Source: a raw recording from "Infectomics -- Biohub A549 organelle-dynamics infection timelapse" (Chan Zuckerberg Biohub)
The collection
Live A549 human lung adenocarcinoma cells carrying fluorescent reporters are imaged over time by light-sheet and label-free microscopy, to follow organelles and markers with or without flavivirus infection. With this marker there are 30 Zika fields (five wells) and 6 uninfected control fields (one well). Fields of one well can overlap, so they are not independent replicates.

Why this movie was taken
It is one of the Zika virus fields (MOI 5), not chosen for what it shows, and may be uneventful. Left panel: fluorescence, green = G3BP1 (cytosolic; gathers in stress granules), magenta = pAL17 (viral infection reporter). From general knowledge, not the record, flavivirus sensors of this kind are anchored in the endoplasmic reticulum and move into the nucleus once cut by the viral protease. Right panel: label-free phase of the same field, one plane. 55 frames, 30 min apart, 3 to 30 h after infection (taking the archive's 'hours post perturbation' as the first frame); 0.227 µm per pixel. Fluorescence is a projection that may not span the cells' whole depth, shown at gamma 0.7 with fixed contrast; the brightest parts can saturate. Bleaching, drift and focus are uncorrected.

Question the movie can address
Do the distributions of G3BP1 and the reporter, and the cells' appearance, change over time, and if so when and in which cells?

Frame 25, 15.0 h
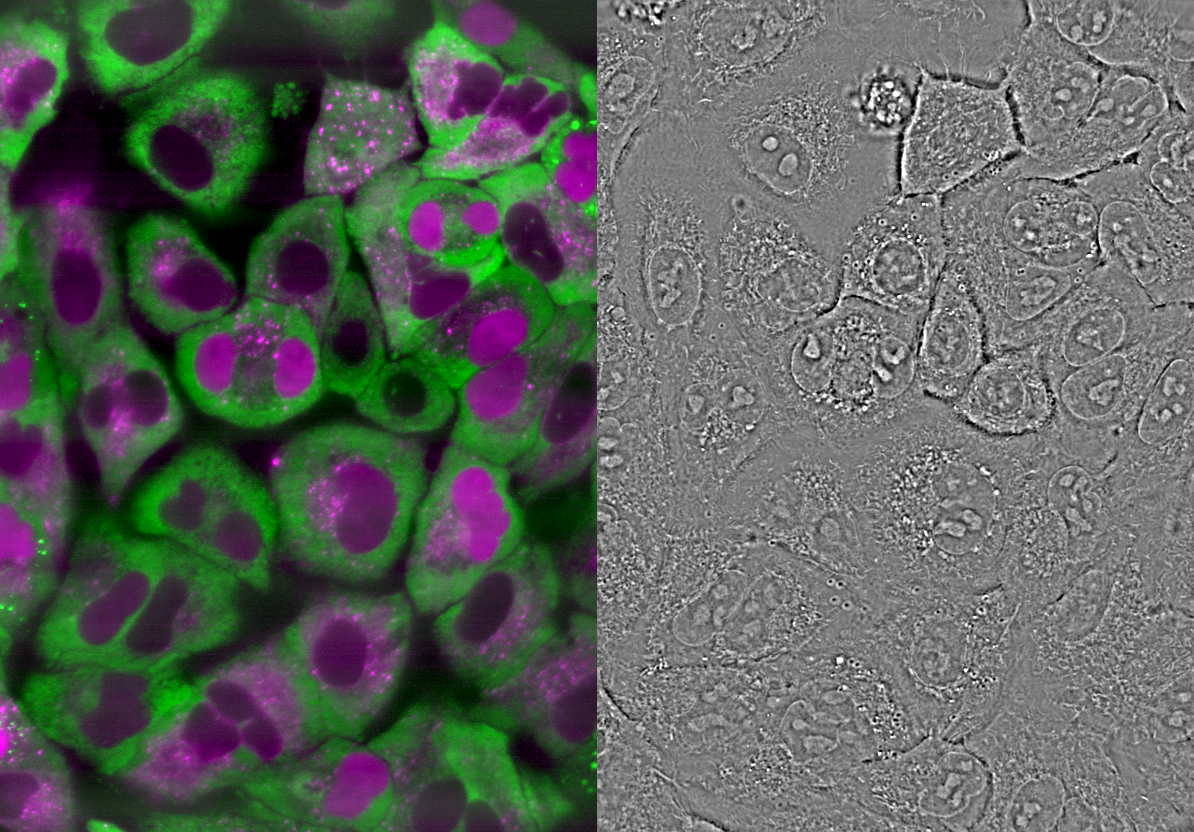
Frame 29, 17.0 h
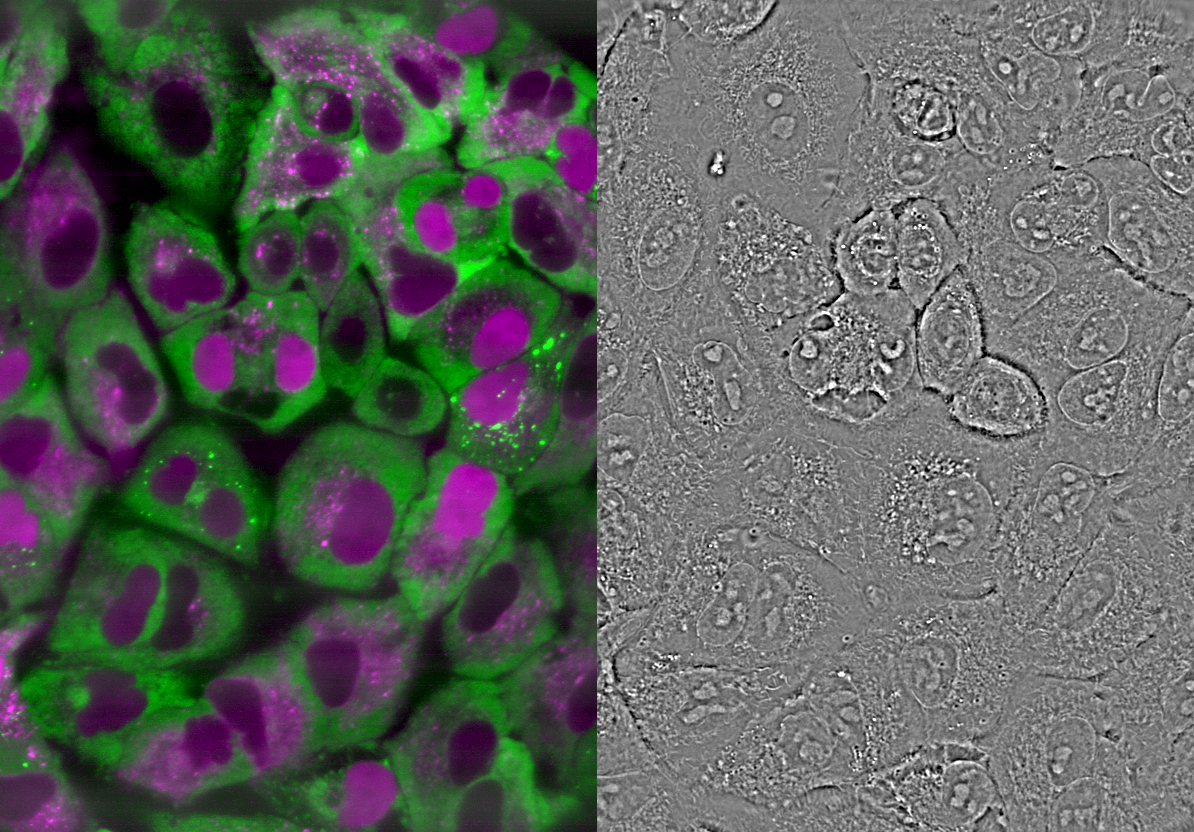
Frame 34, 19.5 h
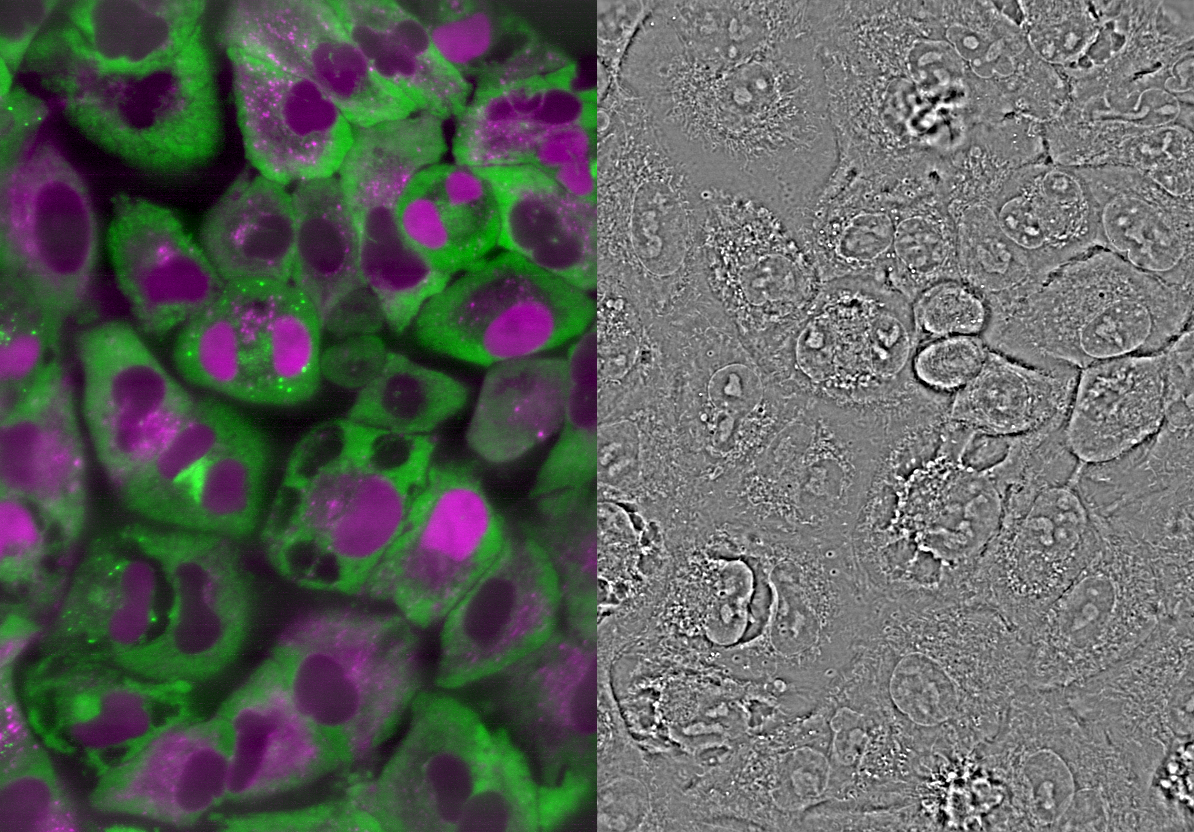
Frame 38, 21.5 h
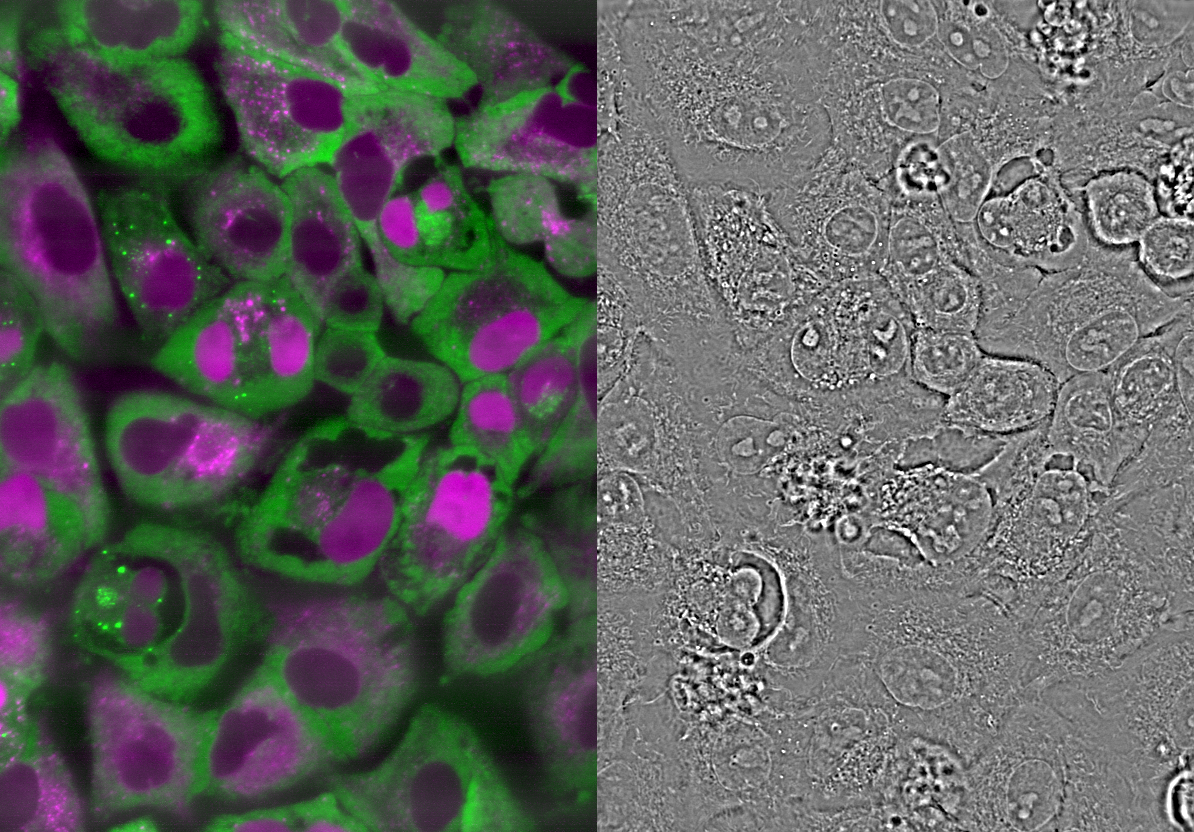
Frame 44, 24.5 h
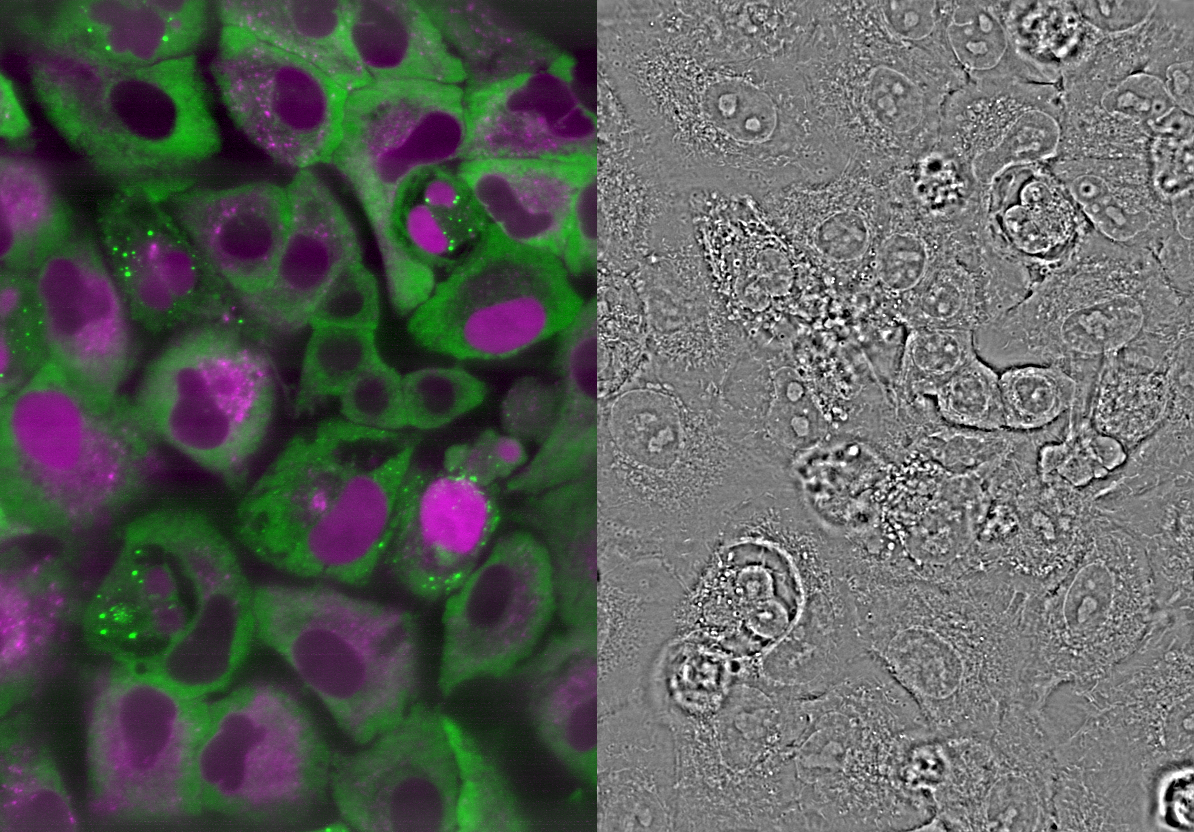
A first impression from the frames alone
G3BP1 may shift between one juxtanuclear body and dispersed stress granules. Seen: in the flat binucleate daughter peripheral granules come first and thin out as the dense body brightens. In the larger and small binucleate cells and the lower-left sister, the juxtanuclear patch weakens or disperses as granules appear. Inference: the two assemblies may compete for a limited G3BP1 pool, so loss of the body could release G3BP1 for granules, or a body could act as a sink that holds granules back. This would give a spatial explanation for granule suppression, distinct from blocked eIF2α signalling.

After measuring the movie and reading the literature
G3BP1 body sometimes breaks up as granules form
In 4 of 10 hand-picked Zika-infected cells a large body of the stress-granule protein G3BP1 beside the nucleus lost at least half its signal within half an hour as small granules appeared, but other cells kept both or lost the body without gaining granules, and the amount of free G3BP1 did not predict which happened.

The stress-granule protein G3BP1 is mostly diffuse in these A549 cells. In some Zika-infected cells it builds up in one large body beside the nucleus, and the reader proposed that this body and dispersed granules trade places because they compete for G3BP1.

The trade is visible in all four named cells. In the small right binucleate cell the body reaches 28% of cell signal above the diffuse level, is 21% at 23.0 h and gone at 23.5 h, when granules start to appear. The larger binucleate cell and the lower-left sister do the same at 19.5 and 20.0 h. The flat daughter runs the other way: 40 granules at 16.5 h fade to 8 by 18.0 h while a body grows.

It is not a rule. Across ten hand-picked infected cells in four wells, 4 lost at least half a body in one frame with granules gained by the next (three here, one in D5). Shifted traces give 0.93 cells on average, but selection makes that test only indicative. Four of eight body drops brought no such gain, and 47 of 75 frames with a body also had granules. In the left apposed cell the two grow together. Two uninfected movies from one well show neither structure by eye, and strict spot counts peak at 94-95 against 188-368 in Zika fields; the automatic body finder failed, so body absence is a visual judgement.

Competition for a limited pool is not supported. The body is large enough to matter, and diffuse signal fell as the small cell's body grew. But that cell had no granules at its highest diffuse level, and the flat daughter's granules dissolved without a fall in it. Diffuse level and granules correlate positively in one of ten cells, negatively in another. A shared trigger fits better, but that is inference: nothing in the movie reports translation, viral RNA or the body's identity, and the viral reporter is not concentrated in it. Most of the named cells bleb soon, so shared decline in dying cells is a serious rival.

Projection could contribute, because a body may leave the imaged slab as a cell rounds. Neighbours stayed nearly as bright and sharp at the switches, which rules out refocusing of the whole frame but not movement of one cell.

G3BP1 at Zika replication sites, and sequestration as a cause of few granules, are already published (PMC6613768). PMC10830107 reports no such enrichment in infected A549 cells. What remains new is the timing within single living cells, in a minority of those examined.

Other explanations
1. Limited pool, body as sink (reader's; about 15%). For: the small cell's body region held up to 49% of disc signal, and diffuse signal fell 0.30 to about 0.18 as it grew. One C5 cell has diffuse level and granules positively correlated (+0.50, p=0.049). Two cells run granules-first then body (flat daughter, D5 lower). Against: diffuse level versus granules is significantly positive in only 1 of 10 cells and significantly negative in 1 (B6, -0.58, p=0.018). When a 21% body vanished, granules took about 1% at once and 5% later. Coexistence is common.
2. Coincidence or shared decline in dying cells (about 25%). For: the blebbing above; vacuoles or swelling. Against: same-frame match in 4 cells, two of which (small cell, D5 upper) stay attached for hours.
3. Optical: rounding or moving out of the projected slab (about 10%). The projection may not span the cell, so a body could leave the slab as the cell deforms. Against: neighbour brightness at the switch in the 4 cells changed 2-7% and sharpness by 2-14%, far less than the body; peripheral granules appear anew; puncta stay in place. Frame-wide refocus is excluded, single-cell movement is not.
4. Aggresome or other aggregate (about 5%). For: juxtanuclear place. Against: gone within 30 min in some cells.

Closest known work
- Nearest: PMC6613768 (opened at passages). ZIKV, Huh7, fixed, 24 h. Same: G3BP1 strongly colocalises with dsRNA and is in isolated replication complexes; about 10% of infected cells have granules; the authors propose sequestration of granule proteins, so the sink idea is in print. New here: only the timing within single living cells.
- PMC10830107 (opened): ZIKV/WNV, A549 RL-KO, fixed, 24 h. 10% of ZIKV cells had granules, nearly all such cells p-eIF2alpha positive. It reports that G3BP1 did not enrich in viral replication organelles. This conflicts with calling the body a replication organelle, unless enrichment is lost when granules form; that is untested.
- PMC5531678 (abstract only): ZIKV inhibits eIF2alpha-dependent granules.
- PMC12282152 (abstract only): arterivirus SHFV recruits G3BP1 to replication sites without granules.
- PMC10754076 (abstract only): live perinuclear flavivirus replication compartments; ER, not G3BP1.
- PMC8857493 (abstract only): VCP-NPL4 and granule disassembly.

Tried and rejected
- A relative cytoplasm threshold gave an unstable diffuse level in the larger cell; replaced in a check.
- A loose spot count did not separate infected from control fields. The stricter count did: peaks 188, 202, 235, 368 in Zika fields, 94 and 95 in controls.
- An automatic body finder gave similar counts in Zika and control fields; it failed its positive control. Absence of bodies in controls rests on eye only.
- Frame-to-frame change correlations: negative in 8 of 10 cells, p<0.05 in only two (left apposed cell -0.69, D5 lower -0.66).
- Strict exclusion: rejected by coexistence.
- Granule excess in C5 includes vacuole texture (1-2% baseline).
- Disc totals include neighbours and haze. They were steady at the switch in the small, lower-left and larger cells but fell in D5 upper (830 to 730) and C5 left (2068 to 1690).
- Cells were picked because they had bodies, so no incidence is claimed.
- Searches found no live record of the switch; open PMC only.

